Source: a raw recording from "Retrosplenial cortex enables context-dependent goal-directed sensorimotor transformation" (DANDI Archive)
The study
Thirsty head-fixed mice learn to lick for water after a brief whisker deflection, rewarded in only one of two background noises; licking after a tone is always rewarded. It asks how context changes cortical activity between sensation and movement. In some sessions a blue laser is aimed at one cortical site per trial.

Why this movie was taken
One of many task sessions, not chosen for its content. Awake mouse PB185, VGAT-ChR2 inferred (laser excites inhibitory neurons). Widefield jRGECO1a dF/F of left dorsal cortex through the skull; brighter means more population calcium, no single cells. Anterior right, lateral up, midline along the bottom; top right corner is outside the brain. Four 5 s trials are joined, so the picture jumps at 5, 10 and 15 s. Frames are 0.1 s (5 averaged); pixels 27.8 µm. Events: 1.0 s whisker, brown noise (rewarded), lick ~1.4 s, water, laser at control site off the left edge; 6.0 s whisker, pink noise (unrewarded), lick ~6.4 s, laser at x 38%, y 17%; 11.0 s tone, no lick, laser at x 16%, y 60%; 16.0 s whisker, lick ~16.3 s, no water, control site. Each laser lasts 1 s. Approximate atlas (x, y %): whisker S1 (36,42), whisker S2 (34,26), auditory (26,18), tongue/jaw S1 (61,41), tongue/jaw M1 (74,52), anterolateral motor (80,66), whisker M1/M2 (70,81), retrosplenial (43,90). A bright spot under the laser is artefact; blood volume is uncorrected.

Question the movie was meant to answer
Does cortical calcium change around stimuli, licks and laser, where and when, and does it differ between trials?

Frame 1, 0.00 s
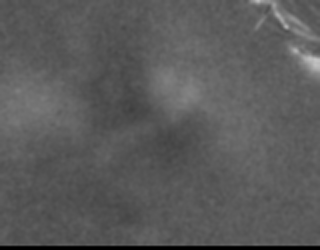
The dorsal cortex of this awake, thirsty mouse has to turn a brief whisker deflection into a decision to lick. In mice generally, whisker input travels through brainstem and thalamus to whisker S1 and S2, which excite whisker motor cortex; licking engages tongue/jaw sensory and motor areas, with anterolateral motor cortex helping to plan it. Background noise sets whether a whisker-triggered lick earns water, so context must act somewhere between sensation and movement. jRGECO1a reports pooled calcium from cell bodies and neuropil, lagging spiking somewhat, and uncorrected blood volume can add slower changes. Where the laser hits cortex, ChR2-driven inhibitory neurons should silence nearby excitatory cells, testing whether that site is needed.

One second before the first whisker stimulus, the cortex is in an uneven, low-contrast baseline state. Calcium is modestly higher in lateral somatosensory cortex between whisker S1 and tongue/jaw S1, and in posterior lateral cortex, probably visual areas. It is lower around the anterior part of whisker S1 and in a more medial patch, probably limb S1. Frontal motor areas are nearly uniform, with no focal lick-related signal. Such patchiness fits spontaneous activity or small unrecorded movements, though blood volume could contribute; one frame cannot separate them.

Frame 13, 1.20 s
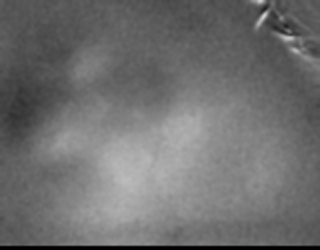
Within 0.2 s of the whisker deflection, and about 0.2 s before the lick, much of medial dorsal cortex becomes active together. Calcium rises from parietal cortex medial to whisker S1, probably including limb/trunk S1, toward retrosplenial and frontal motor cortex, with a weaker rise near anterolateral motor cortex. Whisker S1 is not the peak, and the small S2/auditory focus was already present at stimulus time, so an early, brief sensory response is not isolated here. The breadth better fits whisker input combined with arousal or preparatory movement; the altered pattern at the front edge of the brain also hints at motion.

Before the stimulus the cortex fluctuates quickly. Lateral somatosensory cortex brightens, fades, brightens more strongly at 0.8 s, then falls below its surroundings by 1.0 s. Posterior lateral cortex, probably visual, dips for single frames at 0.1 and 0.4 s, the first together with medial posterior cortex. Such speed argues against blood volume alone; in awake mice, bouts of about 5 Hz activity are shared by visual and retrosplenial cortex (PMC12894671). Posterior lateral cortex is already low by 0.9 to 1.0 s and lifts only partly by 1.2 s. In another recording of this mouse, the control-site laser without stimulus or lick lowers posterior cortex and raises no medial activity, so the laser is an unlikely cause of the medial rise.

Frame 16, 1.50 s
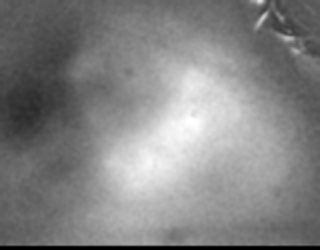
Around the lick at about 1.4 s, the broad early activation becomes a strong sensorimotor band, probably as the mouse begins moving its mouth and body. Calcium first peaks in medial somatosensory cortex, probably limb/trunk S1, at 1.3 s. By 1.4 s the peak includes cortex near the forelimb and tongue/jaw S1 border, and by 1.5 s strong signal extends laterally through tongue/jaw S1. Tongue/jaw M1 and anterolateral motor cortex also rise, but less. Starting before the lick and growing through it, this order fits postural movement followed by orofacial motor commands and touch feedback, though indicator lag prevents separating them.

Whisker S1 rises only modestly and stays dimmer than the band, so movement probably outweighs whisker input by now. A smaller focus behind whisker S1, possibly parietal or higher visual cortex, peaks at 1.3 s and fades by 1.5 s. Posterior lateral cortex, probably visual, shares that brief rise at 1.3 s, then sinks about 1% below baseline by 1.5 s while the band still grows, so the activation is not a uniform brightening of the cortex.

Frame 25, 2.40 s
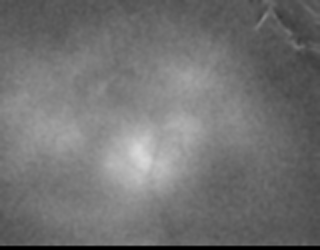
The sensorimotor activation passes its peak and winds down, leaving activity mainly in medial somatosensory cortex, probably limb/trunk S1. That cortex is strongest at 1.6 to 1.7 s, where part of it reaches the top of the display range, about 0.2 to 0.3 s after the lick, probably reflecting postural movement and its touch feedback while the mouse takes water. Tongue/jaw S1 and frontal motor areas are still raised at 1.8 s, then fade sooner, with only a weak lateral orofacial remnant by 2.4 s. jRGECO1a decays over hundreds of milliseconds, so spiking probably falls before the signal does. The weakening front-edge motion pattern fits a quieter animal. A narrow dark line splits the remaining focus, perhaps a vessel or a border between limb maps.

Posterior lateral cortex, probably visual, is darkest at 1.9 s, then climbs from the expected laser end and is mildly bright, about 3%, by 2.4 s. In another recording of this mouse, the control-site laser with no stimulus or lick makes posterior lateral cortex fall and recover within about 0.3 to 0.4 s of laser end. Light reaching ChR2-expressing inhibitory neurons there is therefore a likely contributor here, so the control site may not be neutral. The area was already low before the stimulus, so ongoing fluctuations contribute too.

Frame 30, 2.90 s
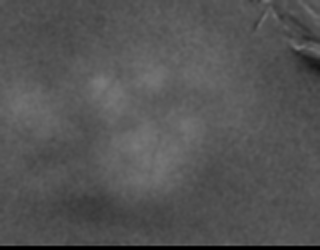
Medial somatosensory cortex, probably limb/trunk S1, falls back toward baseline as the movement and touch drive after the lick dies away. Its focus dims steadily from 2.4 to 2.8 s, leaving a faint broad patch. The orofacial remnant in lateral cortex flickers, then is nearly gone by 2.9 s. This stepwise loss over about 0.4 s fits falling spiking smoothed by jRGECO1a decay. The dark line keeps its place as both sides dim, which favours a vessel over a border between active maps.

A small focus persists between whisker S1 and S2 from 2.5 s and extends into whisker S1 by 2.8 s, so it stands out against the fading background. It may reflect whisking or other whisker input, though whiskers were not recorded here. Medial posterior cortex, near retrosplenial, darkens by 2.9 s; reduced activity is likelier than blood volume alone, given the speed. A weak front-edge pattern appears at 2.5 s but hardly changes from frame to frame through 2.9 s, which fits an animal resting in a slightly different posture better than continuing movement.

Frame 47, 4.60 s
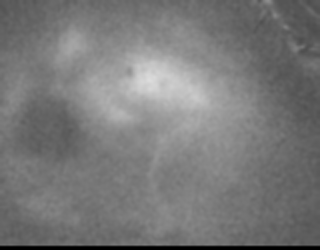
With no cue or laser, the cortex builds a new activation, probably driven by spontaneous whisking or face movement. Whisker S1 stays mildly raised while lateral somatosensory cortex flickers from 3.2 to 3.8 s, then calcium spreads widely toward tongue/jaw S1 from 4.0 s. By 4.6 s activity peaks between whisker S1/S2 and tongue/jaw S1, with smaller foci in whisker S1 and near auditory cortex. Unlike around the lick, medial limb/trunk S1 stays comparatively dim and the front edge is still, suggesting a different movement or internal state; an unrecorded lick remains possible.

Posterior lateral cortex, probably visual, holds a focus until 4.2 s, then drops with medial posterior cortex for a single frame at 4.3 s and is back at 4.4 s; by 4.6 s one lateral patch is dim again. Such speed favours a brief, shared drop in spiking over blood volume. These flickers happen without laser, but they are much briefer than the low during the trial 1 laser, so they do not exclude a light effect there. The medial line now appears bright, fitting a vessel whose blood volume or position changed.

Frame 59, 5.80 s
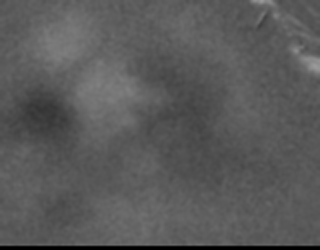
The cortex first lets part of the spontaneous activation of trial 1 fade: lateral somatosensory cortex loses about a third of its signal by 4.8 s, with whisker S1 briefly as strong, but a lateral focus and a bright posterior lateral area remain at 4.9 s. The change at 5.0 s is a splice, so the end of that activation is not seen, and what follows is a new pre-stimulus baseline in pink noise.

That baseline is also active. Calcium begins between whisker S1 and S2, moves toward tongue/jaw S1 by 5.2 s, and forms an arc through both by 5.4 to 5.6 s, skirting a dimmer medial part of whisker S1. By 5.8 s the arc has fallen below its surroundings, leaving modest signal near whisker S1 and auditory cortex. The front edge of the brain stays steady, so motion is an unlikely cause; small face movements or quiet-wakefulness fluctuations are probable. A similar fall preceded the first whisker stimulus, though two cases may be coincidence.

Posterior lateral cortex, probably visual, dips at 5.3 s, brightens at 5.4 s and is focally dark by 5.6 s, again without laser. Brief dips of this kind therefore belong to its ongoing activity.

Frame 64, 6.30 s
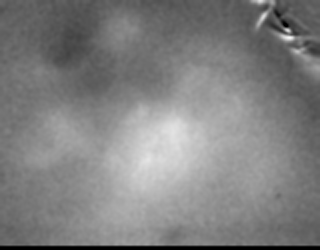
The mouse recruits medial sensorimotor cortex before its lick even though pink noise makes whisker licking unrewarded. A focus near retrosplenial cortex appears around stimulus time, medial activity then spreads, and by 6.3 s medial somatosensory cortex, probably limb/trunk S1, peaks with a weaker rise toward tongue/jaw S1 and frontal motor cortex. Trial 1 was similar 0.3 s after its stimulus, so preparatory or postural movement is the likely shared cause. Returning front-edge distortion from 6.1 s supports movement.

Lateral cortex goes the other way. A surge between whisker S1 and tongue/jaw S1 at 5.9 s precedes the stimulus and is mostly gone by 6.1 s, so the pre-stimulus fall I noted did not lead straight into this stimulus. Cortex around the laser spot, including auditory cortex and parts of whisker S1 and S2, then dims. This fits inhibitory neurons silencing excitatory cells, though spontaneous decay may contribute. Posterior lateral cortex, probably visual, brightens here, whereas it darkened in trial 1.

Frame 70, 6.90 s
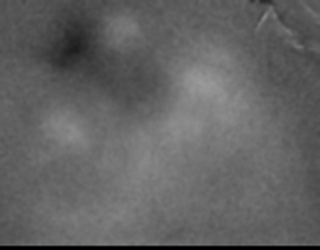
The mouse's medial sensorimotor cortex peaks around the lick and then falls quickly, probably as movement declines. Medial somatosensory cortex, probably limb/trunk S1, is strongest at 6.4 s; its anterior-lateral part, toward tongue/jaw S1, holds on longer through 6.6 s. By 6.9 s, 0.5 s after the lick, it has dropped to about 2%, whereas in trial 1, with water, it was still near 6% 1 s after. The front-edge distortion weakens abruptly at 6.8 s, fitting a quieter animal. Tongue/jaw S1 is now slightly the higher of the two, possibly from residual mouth movement or touch, reversing trial 1's order. Laser also differs, and reduced movement without water is only one explanation, so reward alone cannot be credited.

Auditory cortex and whisker S1 darken further on both sides of the laser spot while medial cortex is active. This dip outlasts the earlier spontaneous ones, strengthening the case for inhibitory silencing. Whisker S1 itself keeps about 2% signal through the lick and drops clearly only at 6.6 s, so this trial does not test whether whisker S1 activity is needed for the lick. Posterior lateral cortex, probably visual, keeps a compact focus.

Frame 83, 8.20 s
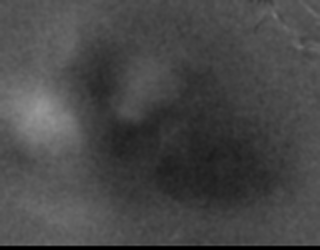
Silenced cortex recovers as the laser ends, then sensorimotor cortex enters a widespread low-activity state. Auditory cortex is still dark at 7.0 s, lightens by 7.1 s and matches its surroundings by 7.3 s. This fits excitatory cells resuming firing once ChR2-driven inhibition stops, and strengthens the silencing interpretation; whisker S1 recovers too, without a clear rebound burst.

Cortex between limb and tongue/jaw S1 re-brightens slightly at 7.1 s, and somewhat stronger front-edge distortion from 7.1 to 7.6 s suggests small renewed movement.

As that distortion weakens, tongue/jaw S1 darkens by 7.8 s, lifts partly at 8.0 s, and then a deeper low spreads medially and toward frontal motor cortex by 8.2 s. Less movement drive and a shared drop in spiking are probable; delayed blood volume after the lick could add, but the speed argues against it alone. Whisker S1 keeps a brief focus until about 7.9 s, while posterior lateral cortex, probably visual, brightens strongly, so this is not uniform dimming.

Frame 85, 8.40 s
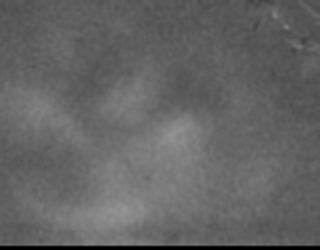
The sensorimotor cortex leaves its low-activity state abruptly. Most of the dimming across limb S1 and frontal motor cortex is gone within 0.1 s, which fits synchronous renewed spiking far better than blood volume, and makes a mainly vascular explanation for the low still less likely. No cue or laser is present, so a spontaneous switch in cortical state is probable. The front edge hardly changes through 8.4 s, so nothing here shows that a large movement drives the recovery, though small face or limb movements cannot be excluded.

The recovery is staggered. Cortex at the anterior side of whisker S1 and S2 peaks at 8.3 s, then fades as medial somatosensory cortex, probably limb S1, strengthens and a focus emerges near retrosplenial cortex by 8.4 s. This order could reflect whisking followed by body movement, or activity spreading medially; two steps cannot decide. Frontal motor cortex recovers but gains only a weak focus. Posterior lateral cortex, probably visual, instead dims from its earlier peak, again running partly opposite to sensorimotor cortex.

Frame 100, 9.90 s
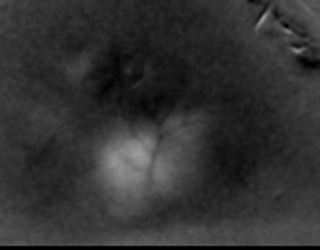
The mouse probably makes a sustained body movement, because medial somatosensory cortex, likely hindlimb/trunk S1, holds a strong activation for over a second with no cue or laser. Calcium surges there by 8.6 s with an arm toward forelimb S1, above a broad rise across cortex. It then contracts to a compact focus by 8.9 s and is still high at 9.2 s. The front edge changes only faintly from 8.6 s and strongly from 9.1 s, so it supports movement but not its onset time.

From 9.3 s the focus declines unevenly while whisker S1 and S2 sink below baseline, and at 9.9 s signal falls by roughly 2 to 4% across all of dorsal cortex in 0.1 s, including the focus and frontal motor cortex. That last step is too fast for blood volume, and a shared drop in spiking or tissue motion, with the front edge still shifting, is likelier. A branching dark vessel emerges across the focus from about 9.1 s. Arteries supplying active cortex generally dilate about a second later, and extra blood absorbs fluorescence, so blood volume may deepen the slower dimming; motion may sharpen vessel edges.

Posterior lateral cortex, probably visual, re-brightens with sensorimotor cortex at 8.6 s, so the opposition I noted is not fixed. A small focus near auditory cortex also persists, cause unknown.

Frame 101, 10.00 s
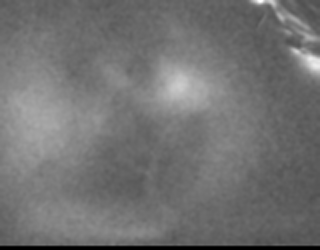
The cortex does not switch state here: the jump at 10.0 s is a splice, so the end of trial 2's limb/trunk activation is never seen. Trial 3 opens before its tone with a different baseline. Calcium peaks in lateral somatosensory cortex between whisker S1 and tongue/jaw S1, probably lip or nose representation, as in earlier uncued activations. Small face movements or spontaneous activity are likely drivers. Strong front-edge distortion suggests movement or a shifted posture, but one frame cannot show which.

Limb/trunk S1 is now relatively dim, while posterior lateral cortex, probably visual, and a medial band near retrosplenial cortex are raised. Facial somatosensory and posterior cortex can therefore be high together, again arguing against a fixed opposition. The branching vessel that was dark over limb cortex is now faintly bright, consistent with state-dependent blood volume or position.

Posterior cortex near the coming laser site starts moderately active, giving a reference for any silencing after 11.0 s.

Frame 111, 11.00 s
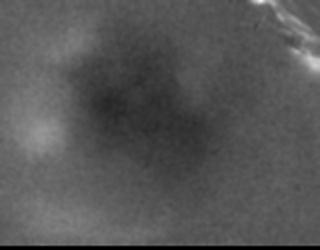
The resting cortex swings repeatedly between active and quiet before the tone, probably through synchronized fluctuations in network excitation. Lateral somatosensory cortex loses its focus by 10.2 s, regains a small one at 10.3 s, then darkens with whisker S1 at 10.5 s. A broad rebound at 10.7 to 10.8 s extends toward tongue/jaw S1 and frontal motor cortex, though whisker S1 stays near baseline. In other work, barrel cortex neurons fluctuate together at a few hertz during quiet wakefulness. The steady front-edge distortion now favours a shifted posture over the movement I suggested.

Medial posterior cortex, near retrosplenial, dips twice, at 10.6 and 10.8 s, and recovers within 0.1 s each time, too fast for blood volume alone; posterior lateral cortex drops with it the second time. By 11.0 s whisker S1 and neighbouring limb S1 are low, so the tone meets a quiet somatosensory cortex. The fall is centred between whisker and tongue/jaw S1, far from the laser target, so another spontaneous trough is likely, although the laser is just starting in this frame. Modest signal near auditory cortex has hardly changed over the preceding 0.7 s, so it is ongoing activity rather than a clear tone response. The posterior focus lies at the laser site, so artefact probably contributes.

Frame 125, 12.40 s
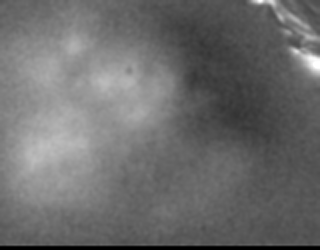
The laser probably silences posterior cortex through ChR2-driven inhibitory neurons, and that cortex recovers quickly afterwards. By 11.1 s cortex medial to the laser spot darkens, and by 11.7 s a deep crescent joins it to whisker S1, reaching about 2 mm from the spot. In a mouse probably lacking ChR2, a laser on similar posterior cortex gives the bright spot without such a sustained dark surround, which favours inhibition. Whisker S1 was already quiet, so part of its dimming may be spontaneous. By 12.2 s, just after laser end, posterior cortex is brighter than its surroundings, over more than the spot itself, and by 12.4 s whisker S1 and the S2/auditory region are active too. Posterior signal only slightly exceeds its level of 10.0 to 10.4 s, so this may be mostly a return to the earlier state; whisker S1 overshoots more. Rebound firing on release from inhibition is possible, but a spontaneous upswing could look the same, and trial 2 showed no clear rebound.

The auditory focus does not rise after the tone and fades to baseline by 11.5 s, so no tone response is shown. Tongue/jaw S1 activates from 11.4 to 11.9 s without a lick, perhaps small mouth movements, then falls low with nearby motor cortex. Medial limb/trunk S1 never surges and the front edge stays steady, as expected without a lick, but the dark crescent includes this cortex, so the laser may itself have held it down.

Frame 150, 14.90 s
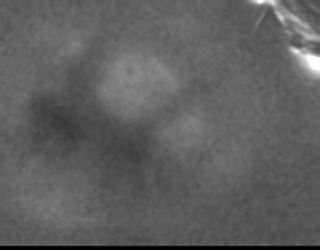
Posterior cortex ends its bright phase after the laser, and lateral somatosensory cortex then starts a new activation, probably from whisking or face movement. The ending is not a smooth decay: whisker S1 fades by 12.8 s and jumps back at 12.9 s, while posterior lateral cortex stays near 4% through 12.9 s and falls to about 1% between 12.9 and 13.1 s, which suggests an abrupt drop in spiking. The low in tongue/jaw cortex also ends suddenly, becoming bright at 13.0 s, before a separate compact trough forms anterior to whisker S1 at 13.1 to 13.3 s. That patch is bright by 13.5 to 13.6 s, a reversal within 0.3 s that favours synchronized renewed spiking over blood volume. The front edge changes at 13.6 s, so movement accompanies the activation but is not seen to precede it. Activity then moves toward whisker S1 and S2, forms an arc at 14.5 s, peaks toward tongue/jaw S1 at 14.7 s, and settles into a rounded focus near whisker S1/S2 by 14.9 s, perhaps following the facial map.

Limb/trunk S1 and posterior cortex dim by 14.1 s. Posterior lateral cortex brightens again at 14.2 to 14.4 s, then drops abruptly at 14.5 s and is darkest at 14.7 s together with medial posterior cortex. Limb S1 stays near baseline, with a weak focus toward its forelimb side by 14.9 s. Posterior cortex can therefore darken briefly without light, though not for the whole second seen under the laser.

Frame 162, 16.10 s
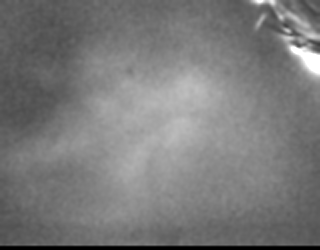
Whisker deflection, combined with arousal or preparation to move, probably drives much of dorsal cortex into activity together, 0.1 s after the stimulus and 0.2 s before the lick. By 16.1 s calcium is up from whisker S1 to tongue/jaw S1, through limb/trunk S1 and into frontal motor cortex, with a medial band toward parietal cortex. The front edge, steady since the 15.0 s splice, now shifts, so movement has probably begun. Such breadth recurs in all three whisker trials but not after the unlicked tone, where the laser may have suppressed medial cortex. In another recording of this mouse, a tone followed by a lick brings a similar medial surge, so it follows licking and movement rather than whisker input alone.

Part of the rise predates the stimulus. Tongue/jaw S1 is active at 15.1 s and low by 15.5 s; a focus beside whisker S1 at 15.7 s then becomes two by 15.9 s. The medial surge is what is new.

Posterior lateral cortex, probably visual, is left out of the rise, falling slightly from 15.9 s. Both this trial and trial 1 aim the laser at the control site, which in other recordings of this mouse lowers posterior cortex, so light may hold it back; but it also dipped with medial posterior cortex at 15.7 s, before the laser, so ongoing fluctuations contribute.

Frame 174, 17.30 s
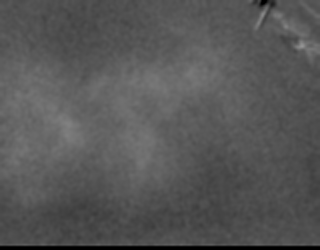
The mouse's medial sensorimotor cortex surges with the unrewarded lick, probably through body movement and touch feedback, and then shuts down. Medial somatosensory cortex, probably limb/trunk S1, is intensely active at 16.3 s. It dips slightly at 16.5 s as its peak shifts anteriorly, then strengthens again by 16.7 s with a broad arm toward tongue/jaw S1 and frontal motor cortex. A second movement bout may explain this. From 16.9 s the focus contracts, and by 17.3 s it is nearly gone while frontal and medial cortex turn low. Front-edge distortion weakens alongside, fitting a quieter animal. The dark line reappears in place, again favouring a vessel.

This cortex is still strongly active 0.6 s after the lick without water, so missing water alone probably does not explain trial 2's early fall.

Posterior lateral cortex, probably visual, rises briefly to about 2.5% at 16.2 s, declines while medial cortex stays active, is darkest at 16.8 s, and brightens after the laser ends at 17.0 s, as in trial 1. The control-site laser alone produces a low followed by recovery in another recording of this mouse, so a light effect probably contributes, although movement stops then too.

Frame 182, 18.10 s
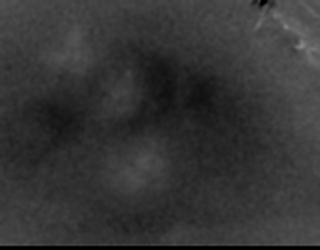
The cortex drops from patchy activity into a widespread low within about 0.2 s, probably as spiking falls together across somatosensory and posterior areas. The fall starts in tongue/jaw S1, already dark by 17.6 s, perhaps as orofacial drive ends. Calcium meanwhile peaks between whisker S1 and S2, shifts toward tongue/jaw S1 at 17.7 s and is back by 17.8 s, fitting whisking or spontaneous fluctuations. By 18.0 s that focus gives way to a dark crescent on its anterior side, and by 18.1 s the low deepens across tongue/jaw S1.

Medial limb/trunk S1 is relatively spared: it rises only slightly at 18.0 s and stays near baseline while its surroundings fall, so it stands out as a compact focus without a real surge, and the front edge shows no movement. The lick surge was strongest there, so delayed blood volume alone would not spare it. A similar low followed trial 2's unrewarded lick, but two trials cannot link it to missing water.

Posterior lateral cortex, probably visual, darkens strongly from 17.9 s, almost a second after laser end, so light is not needed for it to fall, even if the laser contributed earlier in the trial.

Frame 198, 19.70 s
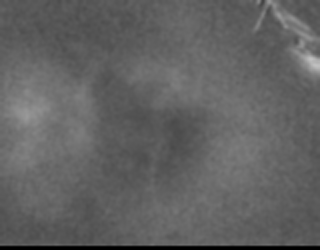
Sensorimotor cortex sinks into its deepest low of the movie, probably a shared, sustained drop in spiking, then exits in steps. By 18.4 s the low covers whisker S1, tongue/jaw S1 and frontal motor cortex, by 18.6 s it has taken the limb/trunk focus, and at 18.7 s it is deepest and includes posterior cortex, with its core at the bottom of the display range. Frontal and medial cortex lift abruptly at 18.8 s, relapse at 19.0 s and recover again by 19.2 s, with calcium rising near retrosplenial cortex, while the trough contracts between whisker S1 and tongue/jaw S1. Delayed blood volume may deepen so long a low, but 2 to 3% swings within 0.1 s and its final loss between 19.4 and 19.7 s favour changing spiking.

At 19.7 s activity is broadly higher, strongest in posterior lateral cortex, probably visual. The front edge shifts modestly, mainly at 19.6 s, after the final recovery began, so movement may accompany the exit but is not seen to start it. Limb S1 stays relatively dim, so its surge does not accompany every movement.

Trial 3's tongue/jaw low also ended abruptly without a lick, so missing water is not needed to explain such lows.

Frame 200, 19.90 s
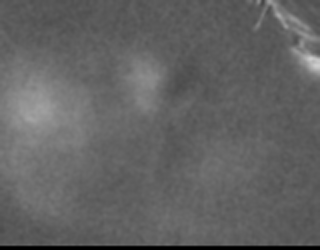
After the long low, lateral somatosensory cortex concentrates its activity into one patch, possibly as whisking or face movement drives part of the facial map. A diffuse rise at 19.7 s becomes a compact focus by 19.8 s, just anterior to whisker S1 and S2, while cortex on its anterior side, toward tongue/jaw S1, turns darker. Such neighbouring gain and loss within 0.1 s fits local spiking changes, possibly with surround inhibition, better than blood volume.

Whisker S1 and limb S1 climb out of their residual trough by 19.9 s without a limb/trunk surge, as frontal cortex slips back. Posterior lateral cortex, probably visual, stays strong and strengthens slightly nearly 3 s after laser end, so light is not needed for it to brighten. The front edge holds its shifted pattern, favouring a new posture over the continuing movement I suggested. The focus lies where the uncued activation ending trial 1 peaked, but reaches only about 3% against nearly 7% there, so it is a modest local event.

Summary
The dorsal cortex turns whisker input into licking while its own activity keeps fluctuating strongly, probably with movement and arousal. jRGECO1a shows this as pooled calcium. In all three whisker trials, medial sensorimotor cortex, probably limb/trunk S1, rose before the lick and peaked around or after it (1.2-1.7, 6.3-6.4, 16.1-16.7 s), with weaker tongue/jaw and frontal motor activity. After the tone without a lick this surge was absent, though the laser may have suppressed that cortex. During the laser near auditory cortex, surrounding tissue dimmed (6.1-7.0 s) and recovered by 7.3 s, fitting ChR2-driven inhibition. Posterior cortex likewise dimmed under its laser (11.1-12.0 s) and was bright at 12.2 s. Between events, lateral facial cortex activated without a cue (4.6, 14.7, 19.9 s), limb/trunk S1 stayed active for over a second (from 8.6 s), and sensorimotor cortex fell into widespread lows (8.2, 18.1-19.0 s) that lifted in abrupt steps. Posterior lateral cortex, probably visual, followed a partly separate course, with dips often lasting one frame and shared with medial posterior cortex (0.1, 4.3, 10.8 s).

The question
Partly. Calcium clearly changes around whisker stimuli and licks, mainly in medial sensorimotor cortex (1.2-1.7, 6.3-6.4, 16.1-16.7 s). This surge is shared by all whisker trials; a tone-lick trial in another recording of this mouse shows it too, and another mouse's unlicked whisker trials under the control laser lack it, so it tracks licking and movement better than whisker input or reward context. It fell soonest in trial 2 (6.9 s), but unrewarded trial 4 stayed active 0.6 s after its lick, so missing water is not a sufficient explanation. An isolated whisker S1 response is not resolved, and auditory cortex did not rise after the tone (11.0-11.5 s). Laser silencing is probable at both cortical sites; a mouse probably lacking ChR2 shows the bright spot without a sustained dark surround. The control site may not be neutral: in another recording of this mouse its laser alone darkens posterior cortex, as probably happened in part here (1.5-2.4, 16.8-17.1 s). With one trial per combination, differing lasers, uncorrected blood volume and large spontaneous changes, context effects cannot be isolated.

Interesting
1. Sensorimotor cortex falls into a broad low about 1.8-2.7 s after both unrewarded licks (8.2, 18.1-19.0 s), then recovers abruptly, within 0.1-0.3 s at the end. This could be a quiet network state after movement. The pattern is clear but not its cause: shallower lows occur without licks in other recordings, and delayed blood volume may deepen them. Haemodynamic correction, electrophysiology and many rewarded and unrewarded licks would test it.

2. Lateral somatosensory cortex activates without cues, with shifting foci and a darker neighbour at 19.9 s. Spontaneous face movements with surround inhibition could explain this. I am confident of the activation but unsure of the mechanism. Face video with mapped whisker, lip and jaw areas would test the movement link, and interneuron imaging the inhibition.

3. Posterior cortex brightens after its laser (12.2 s), only slightly above its level of 10.0-10.4 s, whereas the auditory site shows no clear rebound (7.3 s). Recovery from inhibition may differ by area or state, or this may be a return to the earlier state. Confidence is low, with one trial each. Randomised laser repeats with spike recording, plus opsin-negative mice, would test it.

